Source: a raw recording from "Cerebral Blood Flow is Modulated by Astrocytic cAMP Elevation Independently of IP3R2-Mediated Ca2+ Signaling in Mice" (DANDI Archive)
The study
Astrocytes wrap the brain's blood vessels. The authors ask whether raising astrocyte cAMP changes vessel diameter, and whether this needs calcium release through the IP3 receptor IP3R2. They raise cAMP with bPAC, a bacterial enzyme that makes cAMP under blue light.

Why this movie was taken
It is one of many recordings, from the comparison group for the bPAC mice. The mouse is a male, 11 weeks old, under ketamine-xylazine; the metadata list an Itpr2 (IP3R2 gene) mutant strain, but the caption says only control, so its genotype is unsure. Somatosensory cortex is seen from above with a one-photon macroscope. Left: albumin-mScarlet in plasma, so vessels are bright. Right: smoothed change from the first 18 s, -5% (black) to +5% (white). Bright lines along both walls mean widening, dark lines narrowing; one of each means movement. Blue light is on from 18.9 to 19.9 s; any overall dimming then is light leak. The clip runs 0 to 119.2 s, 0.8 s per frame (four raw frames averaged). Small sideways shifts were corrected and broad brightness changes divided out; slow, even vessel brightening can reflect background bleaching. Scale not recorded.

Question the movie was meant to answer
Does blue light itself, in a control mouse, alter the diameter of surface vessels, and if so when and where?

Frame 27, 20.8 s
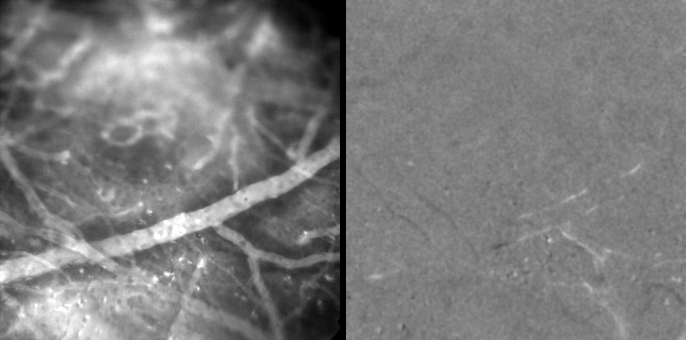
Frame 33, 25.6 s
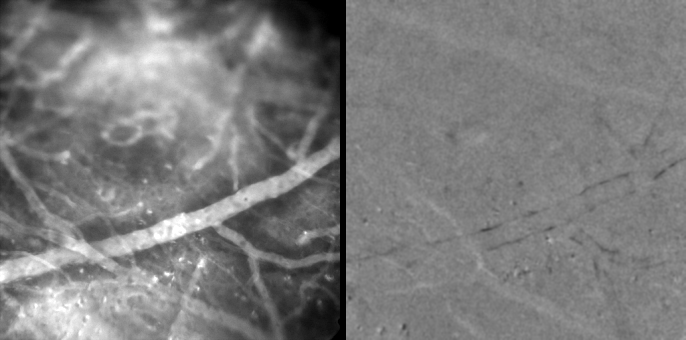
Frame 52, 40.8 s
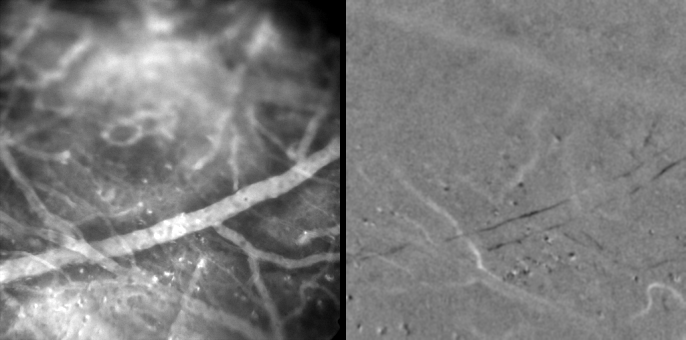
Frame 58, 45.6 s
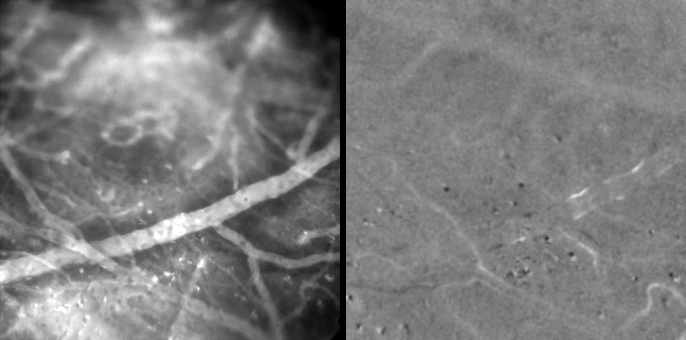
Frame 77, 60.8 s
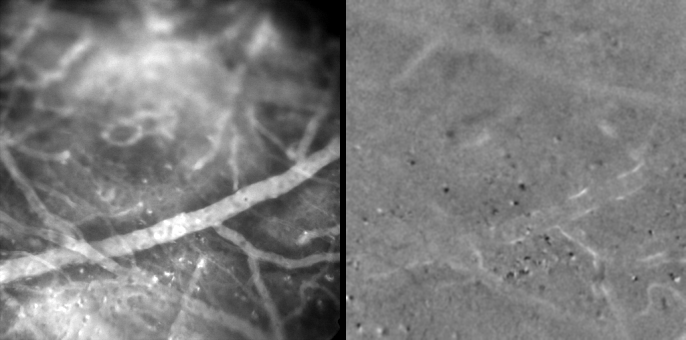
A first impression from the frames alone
One fixed trunk segment relaxes first and most, next to a small side vessel. Seen: paired bright wall lines return to the same short segment at 20.8 s, 44.0-47.2 s, more weakly at 50.4 and 54.4 s, and again at 60.8 s. At 23.2 and 64.0 s the last trace of widening is also there. At 44.0 s it is wide while the trunk on the fork side still has a dark wall. New beyond the notes: the segment coincides with the point where a fine side vessel touches the trunk, visible as a short stub from about 57 s and clearest at 101.6 s. Known: arteriolar relaxation can conduct along coupled endothelium and smooth muscle, and branch points can differ in mural-cell arrangement. Inference: the side vessel may be a branch that conducts relaxation up into the trunk, or the segment may have weaker tone or a softer wall. A common pressure rise acting on a soft spot would explain the size, but less easily the 1-2 s lead.

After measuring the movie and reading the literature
One short artery piece briefly widens alone
In one of the four vessel swings examined in this mouse recording, a piece of a brain-surface vessel little longer than the vessel is wide widened by about 2% some 2-3 seconds before the vessel next to it; it did not lead in the other swings, and what made it widen was not tested.

What could not be tested comes first: no muscle calcium was imaged, vessel types are not recorded, and the same mouse's other recordings show another field. The cause therefore stays inference.

The trunk behaves like an active artery: most of it widens and narrows together. I measured both walls along it from the fluorescence panel. The reader's segment is real. At 44.8 s a stretch 1.4 vessel diameters long was 2.4% wider than at the start. At 43 s it was already wide, while the fork-side neighbour was still narrowed and the far neighbour was at baseline. Both walls moved outward, and the dye column brightened over the same stretch with sharp ends, as expected if that piece became thicker. Focus and position were steady. Averaging and resizing blur this, but could not create it.

The claim of 'first and most' holds for 1 of 4 swings. At 20.8 and 61 s the segment rose with the rest of the trunk. Even at 44 s, faint rises elsewhere were as early (x 135 and x 185-195). The segment exceeded its immediate flanks in all four swings, but one flank is unusually quiet, another site has equal gain, and after allowing for gain the segment is exceptional only at 44 s. It also narrows more at 13 s. A more responsive piece of wall is enough for the other swings.

The small side vessel did not change above 1.3% noise. That test is weak, because no change of known size was used to check it. Abrupt ends argue against relaxation spreading from a branch; the narrow fork-side flank argues against a simple pressure rise. I favour local relaxation of a short ring of muscle, at 0.6.

Short isolated dilations are not unique to this site. This trunk had 4 by the same detector (0.4 expected by shifting), only one longer than a diameter. One vessel in a second control mouse had 10 (0.6 expected), 6 of them clear of a speck and a crossing. But only 2 of 11 vessel stretches clearly exceed chance, the branch in this movie had none at similar noise, and the bPAC movie is too noisy to count. Light is an unlikely trigger: the event began some 21 s later.

The source paper was not found in PMC. The nearest paper opened reports that pial arteriole muscle cooperates over only 17.5-27.5 um in spontaneous vasomotion (PMC10942987). What is left as new is one sharp-ended dilation ahead of its flanks: a new case of a known kind. Scale is unrecorded, so lengths cannot be compared.

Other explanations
1. Side branch conducts relaxation into the trunk (first reader). For: a stub at x 236 meets the segment. Against: no change in the stub (weak test without positive control); abrupt ends instead of gradual spread. 0.15.
2. Soft or low-tone spot under a common pressure rise. For: gain 1.4, stronger narrowing at 13 s as well as stronger widening. Against for 44 s: lead of 2-3 s and fork-side flank still narrow; x 317 has equal gain and did not lead. 0.1 for the 44 s event; about 0.6 for the excess in the other swings.
3. Optical or processing artefact. Against: two width measures, lumen brightness, steady sharpness and position. 0.05.
4. Blue light as trigger. Against: the event starts about 21 s after the light; no lead at 20.8 s. No no-light movie was available. 0.03.
5. Other or unknown: 0.07. A nerve or endfoot signal acting on the unit is an upstream cause compatible with the best explanation; not testable here.

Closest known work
Nearest: PMC10942987 (opened). Two-photon radius changes along 70 um of mouse pial arteriole under pentobarbital correlate (R>=0.3) only over 17.5-27.5 um, and the two walls can move independently. Same: short co-operating units in spontaneous vasomotion. Left as new: a single, sharp-ended, transient dilation ahead of its flanks, seen with both walls and lumen. Differs also in that most of the trunk here is well correlated (first component 70%).
PMC10487464 (opened): same label, macroscope and spontaneous arteriole swings; small hyperaemia to light in awake controls. Differs: single cross-line.
PMC9481242 (opened): optogenetic constriction confined to a few tens of um of pial arteriole. Same: the wall can act in short units. Differs: evoked constriction.
PMC8294852 (opened): smooth-muscle calcium inversely related to diameter, signals reported synchronous. Differs: no isolated units in passages read.
PMC10849963 (opened): stimulation of a single axon dilates a penetrating arteriole; possible trigger. Differs: evoked, other vessel type.
The search allowance ran out, so older work not in titles/abstracts searched may already show this.

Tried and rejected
Side-vessel lead: no signal, but a weak test. A faint line below right of the segment brightened a little around 45 s but does not correlate (|r| <= 0.10, noisy). Whole-movie lag map: 0 everywhere, no consistent leader. Same-field repeat: other field. Dark switching bands in the rec_16130165 trunk coincide with thin vessels crossing it that darken, so not counted as segments. Absolute lumen brightening as a stand-in for width: rejected, since the lumen also drifts up slowly while the trunk narrows; only the step against 35-39 s was used. Clustering of events at fixed sites in rec_16130176: p 0.14.

